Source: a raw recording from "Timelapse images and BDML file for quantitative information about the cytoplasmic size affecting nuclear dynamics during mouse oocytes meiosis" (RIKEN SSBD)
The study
The authors follow live mouse oocytes with normal, experimentally halved or doubled cytoplasm through meiosis I by 3D confocal time-lapse, and test whether cytoplasm size affects the acentrosomal spindle and chromosome alignment.

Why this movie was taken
It is one of a set used to track misaligned chromosomes; the set's name does not establish what happens in this oocyte. Its cytoplasm size is not recorded. Magenta is chromosomes (H2B-mCherry); green is kinetochores (2mNeonGreen-CENP-C). The spindle is unlabelled and may be seen side-on, tilted or end-on. The single panel is a 53 µm field around the chromosomes, smaller than the cell (0.133 µm per pixel). There are 61 frames, listed as 3 min apart, 0 to 180 min from the first frame shown; nuclear envelope breakdown time is not recorded, and only part of meiosis I may be covered. Each frame is a maximum projection of 29 planes 1 µm apart, lightly smoothed and shrunk, with fixed contrast, so depth is lost. Files numbered backwards (inferred) were reversed to play forward. Whole-field shifts may be microscope re-centring.

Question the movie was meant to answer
How do the chromosomes and their kinetochores move and become arranged over time in this oocyte?

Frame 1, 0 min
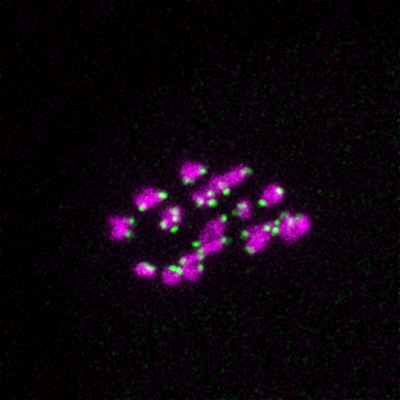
The mouse oocyte is in meiosis I, when it must separate homologous chromosomes. It normally has 20 bivalents, each a homolog pair held together by chiasmata. H2B marks their chromatin and CENP-C their kinetochores; because mouse centromeres lie near chromosome ends, the kinetochores sit at the edges of the chromatin. Each homolog's two sister kinetochores normally act together, so a bivalent is bi-oriented when its two homologs are pulled toward opposite poles. The oocyte has no centrosomes: in other work, microtubules first build a spherical, apolar spindle, and as it becomes bipolar the bivalents move along its surface into a ring, the prometaphase belt [PMC12457643]. The study asks whether cytoplasm size affects how reliably this aligns chromosomes.

Here the bivalents are condensed but unaligned, probably in prometaphase. They form separate or touching masses spread over about 27 by 17 µm, with no plate; fewer than 20 masses stand apart, but the nearly 40 kinetochore signals fit 20 bivalents, some overlapping in projection. Several peripheral bivalents hold both kinetochores toward the middle of the group, with chromatin bulging outward, as expected if they ring a young spindle whose microtubules engage kinetochores from inside. With the spindle unlabelled, this remains an inference. Many kinetochore pairs, including some of these inward-facing ones, already lie along one oblique direction, so the spindle may already be partly polarised; the outermost left bivalent lies across it. One frame cannot show bi-orientation.

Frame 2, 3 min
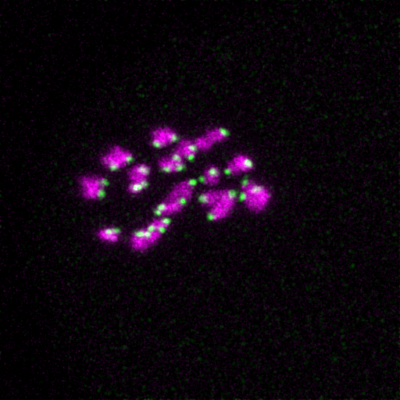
The bivalents are still in a prometaphase-like arrangement, with their individual positions adjusted over these 3 minutes but no plate formed. The group moves about 6 µm almost as a unit; this may be microscope re-centring or drift of the whole spindle region, so I read only relative movements.

Most peripheral bivalents keep their neighbours and still hold both kinetochores inward, so their orientation is stable on this timescale. Larger changes occur within the group. In one elongated mass, the kinetochore at the outer tip moves roughly 1 µm farther from the nearest inner kinetochores, and the intervening chromatin narrows. Two overlapping central bivalents slide by a similar distance, leaving kinetochores at both ends of their combined mass along the same oblique direction. Microtubule pulling on opposed kinetochores would probably stretch chromatin this way, but tilting or two overlapping bivalents sliding apart could look the same in projection. Bi-orientation therefore remains unproven.

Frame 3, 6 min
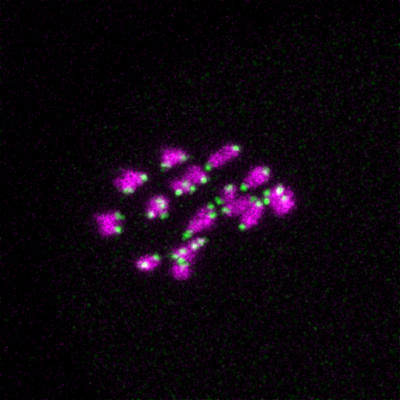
The bivalents are still in prometaphase with no plate, and many kinetochore pairs share an oblique axis, as they already did at 0 min and as expected of a spindle that is becoming polarised. Besides shifting about 4 µm, the group turns roughly 10° in the image plane. Re-centring alone cannot cause a turn, so the spindle region or the whole oocyte has probably rotated.

The elongated upper bivalent separates from its neighbour and shows one kinetochore at each end, about 4.4 µm apart, so most of the narrow, stretched look at 3 min was its own. Next to it, another bivalent's kinetochores move from about 3 to 3.6 µm apart, along a similar oblique direction. In the central pair, kinetochores now cluster at both ends of the shared chromatin mass, along much the same line. Opposed pulling on homologs probably explains this, though tilt could change projected spacing. Most outer bivalents on the opposite side still hold both kinetochores inward, so orientation is progressing unevenly.

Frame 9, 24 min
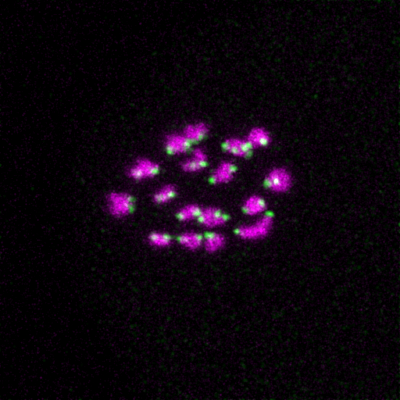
The bivalents are still in prometaphase, and they are redistributing rather than gathering into a plate. The crowded central chain breaks up, most abruptly between 15 and 18 min, leaving separate bivalents around open gaps while the group keeps roughly its overall extent. In that same step most bivalent axes swing about 20° clockwise, while the group's outline hardly turns. Tilting of the spindle in depth could change both the axes and who overlaps whom, so it probably explains much of the break-up; microtubules carrying bivalents around the surface of a growing spindle may add to it.

Stretch comes and goes. The long upper bivalent, which I read as probably under opposed pull, shortens from about 4.5 to 2.4 µm between kinetochores by 12 min, so its apparent bi-orientation was either unstable or altered by tilt. Meanwhile a bivalent on the lower flank, crescent-shaped by 18 min, now bows outward between kinetochores 5 µm apart, as if both ends were pulled.

Several bivalents along the lower side now share a nearly horizontal axis, and alignment across the group is tighter than at 6 min. The outermost left bivalent still holds both kinetochores inward, so orientation remains uneven.

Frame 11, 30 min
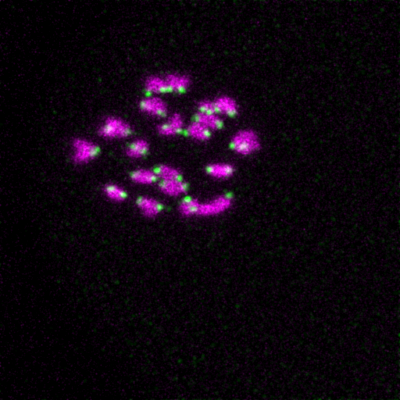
The bivalents remain in prometaphase, still around an open centre with no plate, but more now lie side by side with nearly parallel axes. Three overlaps open up, at the upper left, upper right and lower centre, so I can distinguish about 20 bivalents, the expected mouse number, against about 17 at 24 min. At the lower centre, one mass resolves into two stacked bivalents, each with kinetochores at opposite ends. Tilt could reveal hidden bivalents just as well as microtubules pushing them apart.

Many lower bivalents turn about 15–20° clockwise, whereas the group as a whole turns only about 7°. Rotation of the spindle region therefore explains only part of the turn; separate reorientation of bivalents or spindle tilt in depth must supply the rest.

The crescent-shaped bivalent still spans about 5 µm, supporting sustained opposed pull, although one end now overlaps a neighbour. The topmost pair and outermost left bivalent keep their kinetochores inward, so bi-orientation is probably incomplete.

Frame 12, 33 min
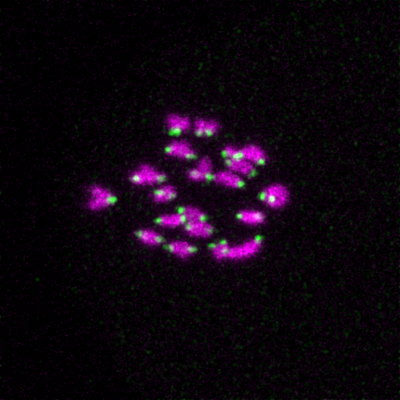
The bivalents are still in prometaphase without a plate, but several now look stretched along a common, nearly horizontal axis. Five on the left side widen their kinetochore spacing, by about 0.2 to 1 µm, and turn roughly 10° toward that axis while the group shows little net rotation. This probably reflects opposed pulling as the spindle axis becomes defined. Tilting of that axis into the image plane could do the same, although the stacked lower pair and the right-hand bivalent hardly lengthen.

Not all join in. The two topmost bivalents separate, both keeping their kinetochores inward, and the left one's close from about 2 to under 1 µm, as if drawn the same way. The outermost left bivalent lags nearly 2 µm outward from its neighbours, kinetochores still facing them. It may be near a future pole, making it a candidate for later misalignment.

Three kinetochores now resolve at the crescent's left end, matching one of its own plus an overlapping neighbour's pair. The crescent still spans about 5 µm.

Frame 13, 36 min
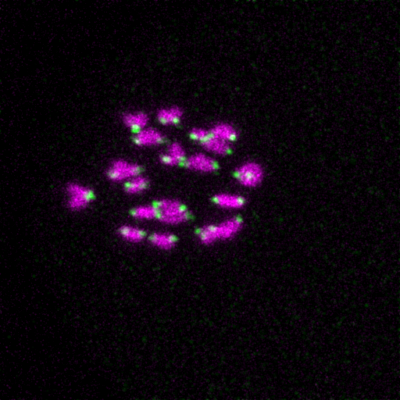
The bivalents remain in prometaphase with no plate, but opposed pulling is probably spreading to bivalents that lagged at 33 min. The lower right bivalent, which had hardly lengthened then, now resolves a kinetochore at each end, with their spacing up from about 2.5 to 3.3 µm. The stacked lower pair lengthens too, its kinetochores moving to roughly 3.6–4 µm apart as the two chromatin masses merge in projection. Since other bivalents hardly lengthen, uniform tilting of the whole group is less likely, though individual tilts remain possible.

Apart from a shift of about 4 µm, the group turns roughly 6–9°, so the spindle region or oocyte has probably rotated again.

The crescent-shaped mass becomes straighter and slightly shorter; overlap with its neighbour leaves its true stretch uncertain. The topmost pair and the far-right bivalent keep their kinetochores inward. So does the outermost left bivalent, although its gap to the nearest inner bivalent narrows by nearly 1 µm, perhaps beginning to recover.

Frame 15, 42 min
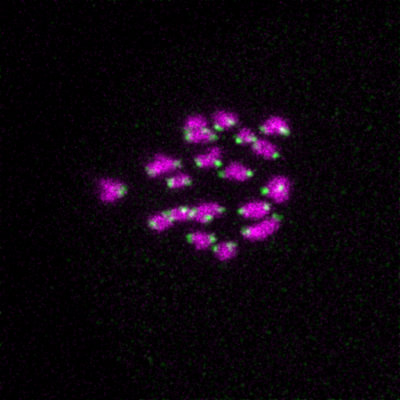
The bivalents remain in prometaphase with no plate, and the outermost left bivalent is falling further behind. The distance from its centre to the two nearest bivalents grows by roughly 1 µm, mostly by 39 min, so the recovery I suggested at 36 min did not hold. Its kinetochores still face the group. It probably lacks effective pull toward the spindle middle, though neighbours moving inward or a tilt could also widen the gap.

At the lower right, the crescent's overlapping neighbour slides clear. The crescent now stands alone with kinetochores about 4.5 µm apart at opposite ends, strengthening the case for sustained opposed pull, while the freed neighbour keeps both kinetochores inward. The overlapping upper right pair also separates.

The group turns roughly 7° clockwise, yet the lower left bivalent swings about 30° the other way, so individual reorientation or out-of-plane tilt must contribute. Another central bivalent's kinetochore spacing shortens from about 4.3 to 3.7 µm, so stretching is not progressing uniformly.

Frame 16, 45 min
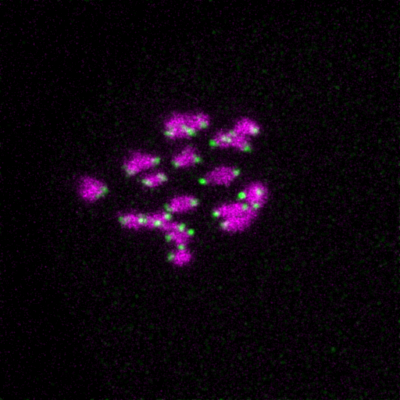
The bivalents are still in prometaphase without a plate, and opposed pulling on the central ones probably strengthens again. Just right of centre, the bivalent whose kinetochores were about 3.7 µm apart at 42 min now spans about 4.6 µm, its left kinetochore drawn clear of the chromatin. Stretch therefore fluctuates, as expected while attachments are still being made and corrected, though tilt contributes to any projected change. Several central and right-hand bivalents turn roughly 5–15° anticlockwise with little matching rotation of the whole group, so a group turn alone does not explain it.

The fastest mover is the lowest bivalent, which slides about 3 µm leftward relative to its neighbours to lie beneath the next one. Both its kinetochores still face inward, so it was probably carried along the spindle surface rather than bi-oriented. The stacked lower pair also separates. On the right, the bivalent that lay just above the crescent closes onto it, and the two now overlap side by side as one broad mass with two kinetochores toward each end, about 4 and 5 µm apart.

The outermost left bivalent remains isolated, but its gap stops growing and may narrow slightly.

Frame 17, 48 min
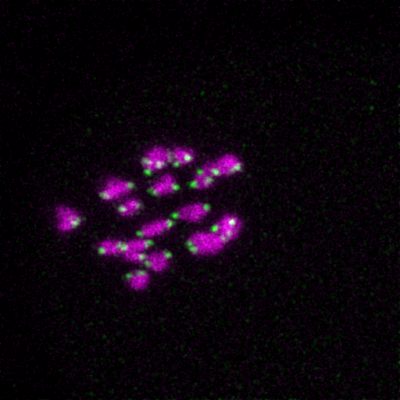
[48 min] The bivalents remain in prometaphase with no plate, while opposed pulling is probably strengthening on one and weakening on another. The group shifts about 5 µm with little overall rotation. In the lower central bivalent, the kinetochores spread from about 3.6 to 4.3 µm apart and the chromatin narrows, while its right-hand neighbour stays stretched at about 4.4 µm. The facing ends of these two close from about 3 to just over 1 µm, so they now lie nearly end to end. By contrast, in the overlapping upper right cluster, a kinetochore that stood at the far lower end is no longer there. One bivalent has probably shortened or tilted, though overlap prevents a firm match.

Several lower bivalents turn roughly 7–13° anticlockwise, aligning more with the central ones. The lowest slides another 2 µm leftward, kinetochores still inward, supporting transport along the spindle surface. The outermost left bivalent holds its gap and inward orientation, so it is not recovering yet.

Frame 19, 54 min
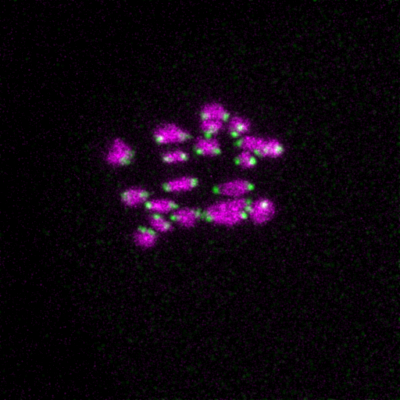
The bivalents are still in prometaphase around an open centre with no plate. The whole arrangement rotates about 17° clockwise, mostly after 51 min, so the spindle region or oocyte has probably turned. Bivalent axes turn roughly 7–17° the same way, leaving many nearly horizontal and parallel.

Within the group, the end-to-end central pair separates, its facing kinetochores moving from about 1.2 to 3 µm apart. The left member shortens from about 4.2 to 3.7 µm while the right stays near 4.5 µm, so pulling still seems to fluctuate, although tilt may contribute. Overlaps at the top and upper right also open.

The mass that holds the crescent and the bivalent that closed onto it at 45 min pulls away from its rounded neighbour and broadens, with multiple kinetochores at both ends, as expected of two parallel bivalents. The crescent's own stretch, seen while it stood alone at 42 min, is not called into doubt by this.

The outermost left bivalent closes by about 1 µm on some inner neighbours, but its kinetochores still face inward, so recovery remains tentative.

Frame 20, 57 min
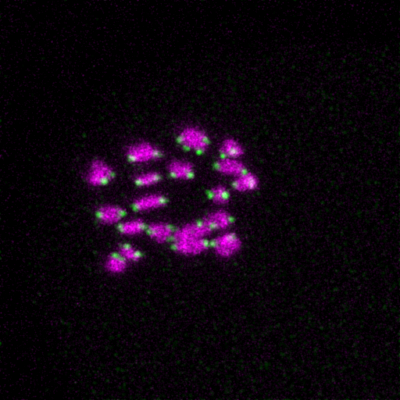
The bivalents are still in prometaphase with no plate, and their open centre has widened. The two formerly end-to-end central bivalents move from about 7 to 9 µm apart between centres, the right one settling against the broad mass that holds the crescent. Transport around the spindle surface probably explains this, though tilt could contribute. The group turns about 5° clockwise, yet several left-hand bivalents keep their axes, so they are partly holding their own orientation.

That mass now looks forked, with several kinetochores at its ends, as expected when the newcomer lies against the crescent and its parallel partner. Overlap prevents firm pairing of some of those kinetochores.

The topmost pair merges in projection while both kinetochore pairs spread, from roughly 2.9 to 3.6 µm and 1.1 to 1.7 µm, perhaps as opposed pulling begins there.

The outermost left bivalent closes another 0.8 µm or so on its nearest inner neighbours. Recovery now looks likelier, although its kinetochores still face inward and the neighbours also shift.

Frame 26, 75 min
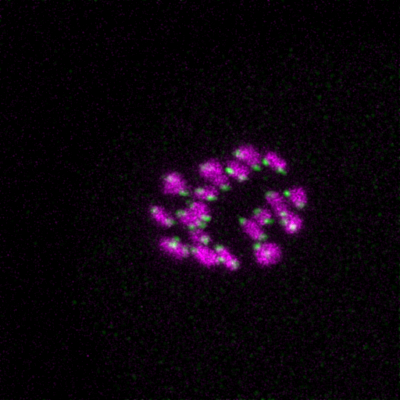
The bivalents remain in prometaphase without a plate, but their axes turn together and regain the close alignment seen around 36–42 min, as expected if they are oriented to one spindle axis. Most turn roughly 35–45° clockwise, largely by 66 min, whereas the group's outer landmarks rotate much less. Microtubules have therefore probably reoriented bivalents within the group, although three-dimensional spindle tilt could also change their projected direction. They now form a belt-like ring around an open centre, probably on the spindle surface, and the group shrinks from about 23 by 18 to 21 by 16 µm. Measured along the shared axis, it narrows from about 21 to 18 µm, which fits the start of congression, though tilt and the turning axis contribute.

From 66 min the broad mass resolves into two elongated bivalents, as expected for the crescent and its parallel partner. Their kinetochores span about 4.5–5.5 µm, then roughly 3–4 µm by 75 min, so stretch still fluctuates or tilt alters it.

The formerly outermost left bivalent draws about 1–2 µm closer to its inner neighbours. Its kinetochores no longer both face inward but lie about 2.5 µm apart along the shared axis, so recovery is likely under way, though bi-orientation is unproven.

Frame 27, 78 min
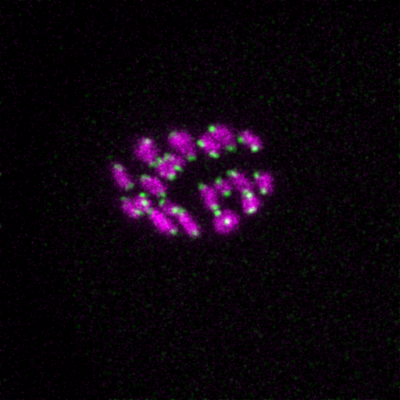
The bivalents remain in prometaphase around an open centre, but the belt is keeping its shared axis while the whole arrangement turns. Besides shifting about 6 µm, the group rotates roughly 10° clockwise with its neighbour relations largely preserved, so the spindle region or oocyte has probably rotated. Many bivalent axes turn about 5–25° the same way; the larger turns suggest some added reorientation or tilt.

On the left, the crowded central mass opens: one elongated bivalent now stands clear with kinetochores about 3.3 µm apart at opposite ends, while its likely partner now overlaps the bivalent above. The lower left bivalent stretches to about 4 µm. The former laggard now lies at the group's upper left and is no longer the outermost; its kinetochores spread from about 2.5 to 3 µm along a similar axis. Opposed pulling on both its homologs is therefore likelier. A slimmer bivalent that was never isolated now forms the left edge.

The rounded lowest right bivalent still differs, with one kinetochore at its inner edge and another over its chromatin. It may be tilted toward the viewer or not yet bi-oriented.

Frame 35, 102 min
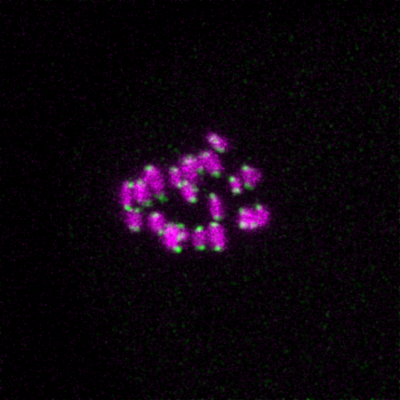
The bivalents are still in prometaphase, but they now look more like a belt around the spindle equator seen obliquely. Most axes turn roughly 25–35° clockwise, chiefly between 87 and 90 min, until they lie nearly parallel and across the group's long dimension. The open-centred oval does not turn equally, so reorientation within the spindle or three-dimensional tilt must contribute to this fast change. Along the shared axis the group now spans only about 13–15 µm, against 16 µm at 78 min, while it stays near 18 µm wide, so the bivalents may be gathering toward the equator.

The bivalents also continue exchanging positions. A lower left one projects outward by 87 min and rejoins the lower row by 93 min, probably drawn back by its microtubules. The former laggard is now one of several parallel bivalents inside the left edge whose kinetochores lie at opposite ends along the shared axis. Overlap hides which one it is, but none there still stands apart, supporting recovery.

The topmost bivalent has instead become isolated by 99 min as its neighbour moves inward. Displaced along the shared axis, probably toward one pole, it is the new candidate for misalignment, although its kinetochores lie at both ends.

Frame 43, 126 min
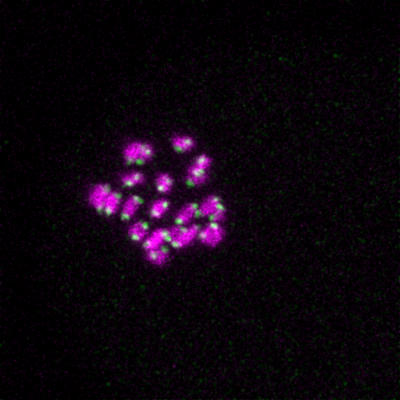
The bivalents have probably organised further into a belt or plate, now seen more end-on, although depth is needed to show alignment. By 111 min the crowded upper cluster opens into separate bivalents, leaving several inside a rounder outline. Most axes then swing clockwise, roughly 45–55° in all, while the group itself turns little. Meanwhile the kinetochores of one inner bivalent close from about 2.4 to 1.4 µm apart. Spindle tilt toward the viewer could explain all of this, whereas loss of pulling would not by itself swing so many axes together. Shorter spacing is therefore weak evidence of detachment.

A longer inner bivalent stretches to nearly 4 µm by 114 min before shortening to about 3 µm, so tension may still fluctuate.

The topmost bivalent is touched by its neighbour again by 105 min, and the upper bivalents overlap until about 120 min, but one stands apart at the top once more at 123–126 min. Misalignment there is therefore not excluded. The rounded bivalent at the lower right edge keeps both kinetochores on its inner side from 114 min, yet they lie about 2 µm apart along nearly the same axis as the other bivalents. It may be bi-oriented on the belt's edge with its chromatin bulging outward, so its inward face alone does not show an error.

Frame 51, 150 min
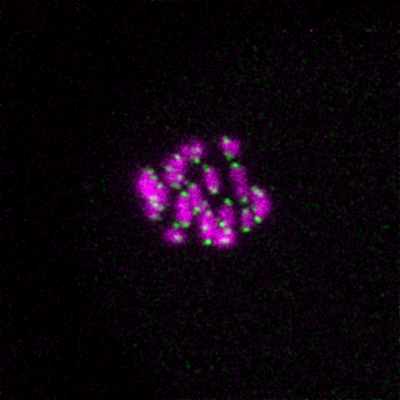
The bivalents remain unseparated and in a belt-like arrangement, now probably seen more side-on as the spindle tilts back. Most axes turn roughly 50–65° anticlockwise, chiefly after 135 min, until they lie nearly parallel and near vertical; the outer landmarks turn much less. Measured along the shared axis of each moment, the group narrows from about 15 to 11.5 µm by 147 min, then reopens to about 14 µm, while its width stays near 17 µm. Such partial reversal in 3 minutes suits a rocking spindle better than steady congression, though some real gathering may contribute.

Many inner bivalents now span about 3–4 µm between opposite kinetochores, including the one that spanned only 1.4 µm at 126 min. This supports my reading that the shorter spacing then reflected tilt rather than detachment.

The topmost and lowest bivalents draw in by 147 min but stand apart again at 150 min, so they may be only the belt's near and far edges. The lowest, whose kinetochores still favour its inner side, remains a candidate for misalignment. The rounded lower right bivalent overlaps neighbours, leaving its orientation unresolved.

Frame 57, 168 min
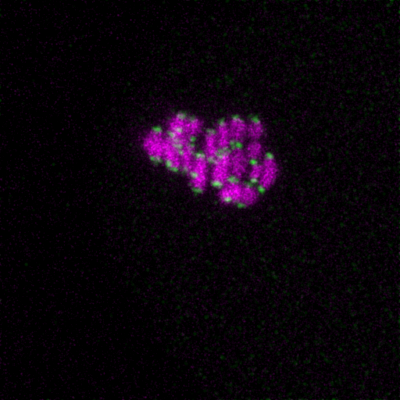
The bivalents remain unseparated, and the belt is becoming more compact along the shared kinetochore axis, probably as outlying bivalents are drawn toward the spindle equator. First, between 156 and 159 min, most axes swing roughly 25–40° clockwise, while the topmost and lowest bivalents keep their places at the group's edges. That speed suits rocking or three-dimensional tilt of the spindle better than separate reorientation of each bivalent. The axes then turn partly back, to near vertical by 168 min.

During that return, the topmost bivalent rejoins its neighbours by 162 min. The lowest projects farthest at 162 min, then draws in beside another and by 168 min appears to carry kinetochores at both ends, weakening it as a misalignment candidate. The group narrows steadily from about 15 to 12 µm while staying nearly 18 µm wide, and its open centre fills. This gives congression more support than at 150 min, although tilt still contributes. The right-hand bivalents lie in overlapping tiers, so this is not yet a clear single plate.

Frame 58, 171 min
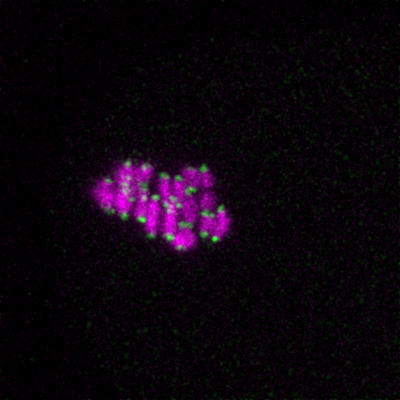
The bivalents remain unseparated in the compact belt, with axes near vertical and little rotation of the group, so the swings seen earlier pause here. The whole group moves about 9 µm with its neighbour relations largely intact, probably re-centring or drift of the spindle region.

Within it, the two lowest bivalents merge in projection into one rounded mass, from about 5 to 3 µm across, and a gap opens beside the right-hand pair. One has probably passed behind the other, by sliding around the belt or by a slight spindle roll. Kinetochores lie above and below this mass, but the upper ones could belong to the bivalent above, so bi-orientation there is unresolved. Left of centre, an overlap opens and a long bivalent stands clear, its kinetochores about 5 µm apart at opposite ends, as expected under opposed pull.

The group stays about 12 by 18 µm and tiers persist on both sides, so congression does not visibly advance.

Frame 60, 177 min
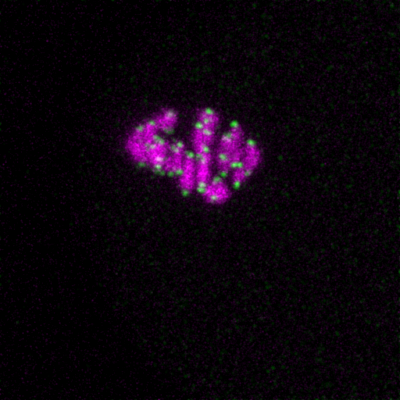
[177 min] The bivalents remain unseparated, and the belt reopens rather than tightening into a plate. Besides shifting about 8 µm, the group turns roughly 7° anticlockwise in outline, while the central bivalents keep near-vertical axes. Upper bivalents that lay right of centre move about 2 µm left and stack into a central column, leaving clear gaps on both sides by 177 min. A roll or tilt of a ring-shaped belt probably explains this, with some sliding around the spindle. The group spreads slightly along the shared axis, from about 12 to 13 µm, so part of the filling I credited to congression at 168 min was probably projection.

The long bivalent left of centre holds about 5 µm between opposite kinetochores, supporting sustained opposed pull. On the far right, the outer bivalent slides roughly 2 µm upward past its neighbour while staying stretched at about 4 µm, so position along the axis still shifts. The rounded lowest mass keeps kinetochores near its upper and lower sides, making bi-orientation likelier but unproven.

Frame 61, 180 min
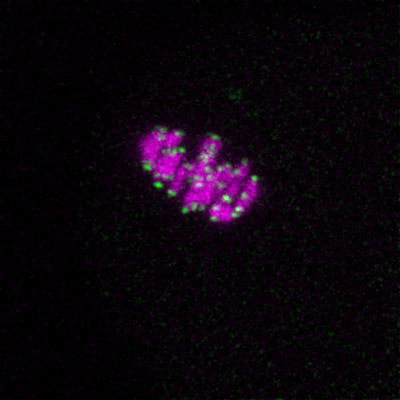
The bivalents remain unseparated in the belt, whose axes turn roughly 30° clockwise while its outline turns only about 10–17° the same way. The spindle region or whole oocyte has probably rotated, but the extra turn of the axes also needs tilt or reorientation, as in the earlier swings. The belt tightens along the shared axis from about 12 to 10 µm, and the gap right of centre closes. Gathering toward the equator and a roll that restores overlap both fit, especially after the reopening at 177 min.

Kinetochores mostly lie toward opposite edges of the belt, supporting widespread opposed pulling. One central bivalent still projects beyond its neighbours toward one side. The rounded lowest mass now shows two kinetochores on its left side, with others to its right that may belong to the neighbouring bivalents, weakening my case for its bi-orientation.

Over three hours, a broad prometaphase group has become a largely co-oriented belt, but this movie ends without a clear single plate or homolog separation.

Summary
In meiosis I, spindle microtubules must pull the two homologs of each bivalent toward opposite poles and gather the bivalents at the equator. Mouse oocytes do this without centrosomes, over hours.

At 0 min the bivalents were condensed but spread over about 27 by 17 µm, several peripheral ones with both kinetochores inward, probably around a young, unlabelled spindle. Many kinetochore pairs already shared an oblique direction, and by 24–42 min most were nearly parallel, with more bivalents stretched, probably by opposed pulling. The arrangement stayed changeable: stretch fluctuated, neighbours exchanged places, and an outlying left bivalent lagged from 33 min, then drew in and probably recovered by 75–78 min. Until 57 min the shared axis lay along the group's long dimension; between 57 and 90 min it came to lie across it, and the group shrank from about 23 by 18 to 19 by 15 µm, forming a ring-like belt. Several rapid swings in axis direction (15–180 min) probably reflect spindle tilt or rocking. From 156 to 168 min the belt narrowed again along its axis, from about 15 to 12 µm, partly reopened by 177 min, and at 180 min measured about 10 µm. No homologs separated.

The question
The movie answers this partly. The bivalents went from a broad group with a partly shared axis (0 min), through closer co-orientation and uneven stretching (24–54 min) and a first narrowing into a belt (57–90 min), to a more compact belt with most kinetochores toward its opposite edges (180 min). Equatorial alignment is less certain, because the projection removes depth and tilt can mimic or hide it: compare 126 min, when one inner bivalent's kinetochores looked 1.4 µm apart, with 150 min, when they were 3 µm apart. At 180 min one bivalent still projects and the lowest mass is unresolved, so complete alignment is not shown. With cytoplasm size unrecorded, this oocyte alone cannot show a size effect.

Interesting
1. Several outer bivalents kept both kinetochores inward with chromatin bulging outward (0–54 min), some with their kinetochore pair already along the shared axis. Inner bivalents were stretched more than outer ones (about 3 against 2.3 µm at 36–54 min), as reported for mouse oocytes, where bivalents in the inner spindle stretch first [PMC12457643]. Microtubules may hold kinetochores while arms are pushed outward, perhaps by chromokinesins. I am fairly sure of the pattern, but not of its cause. Tubulin labelling and Kid inhibition would test it.

2. Most axes swung together by about 20–40° within 3 min (15–18, 87–90, 156–159 min), and by roughly 160° clockwise in all from 0 to 126 min, while the group's outline turned far less. The spindle may be loosely anchored and rocking, or the oocyte rolling. The swing is clear, its three-dimensional cause is not. The original stacks, with tubulin and cortical landmarks, would separate these; actin disruption would test anchoring.

3. Kinetochore pairs were nearly parallel by 24–42 min, before the group narrowed along their axis (57–90 min, and again after 156 min). Orientation and congression may be partly separate steps. I am moderately sure, as tilt distorts width. Three-dimensional kinetochore tracking relative to labelled poles, with cold-stable microtubule staining, would test it.

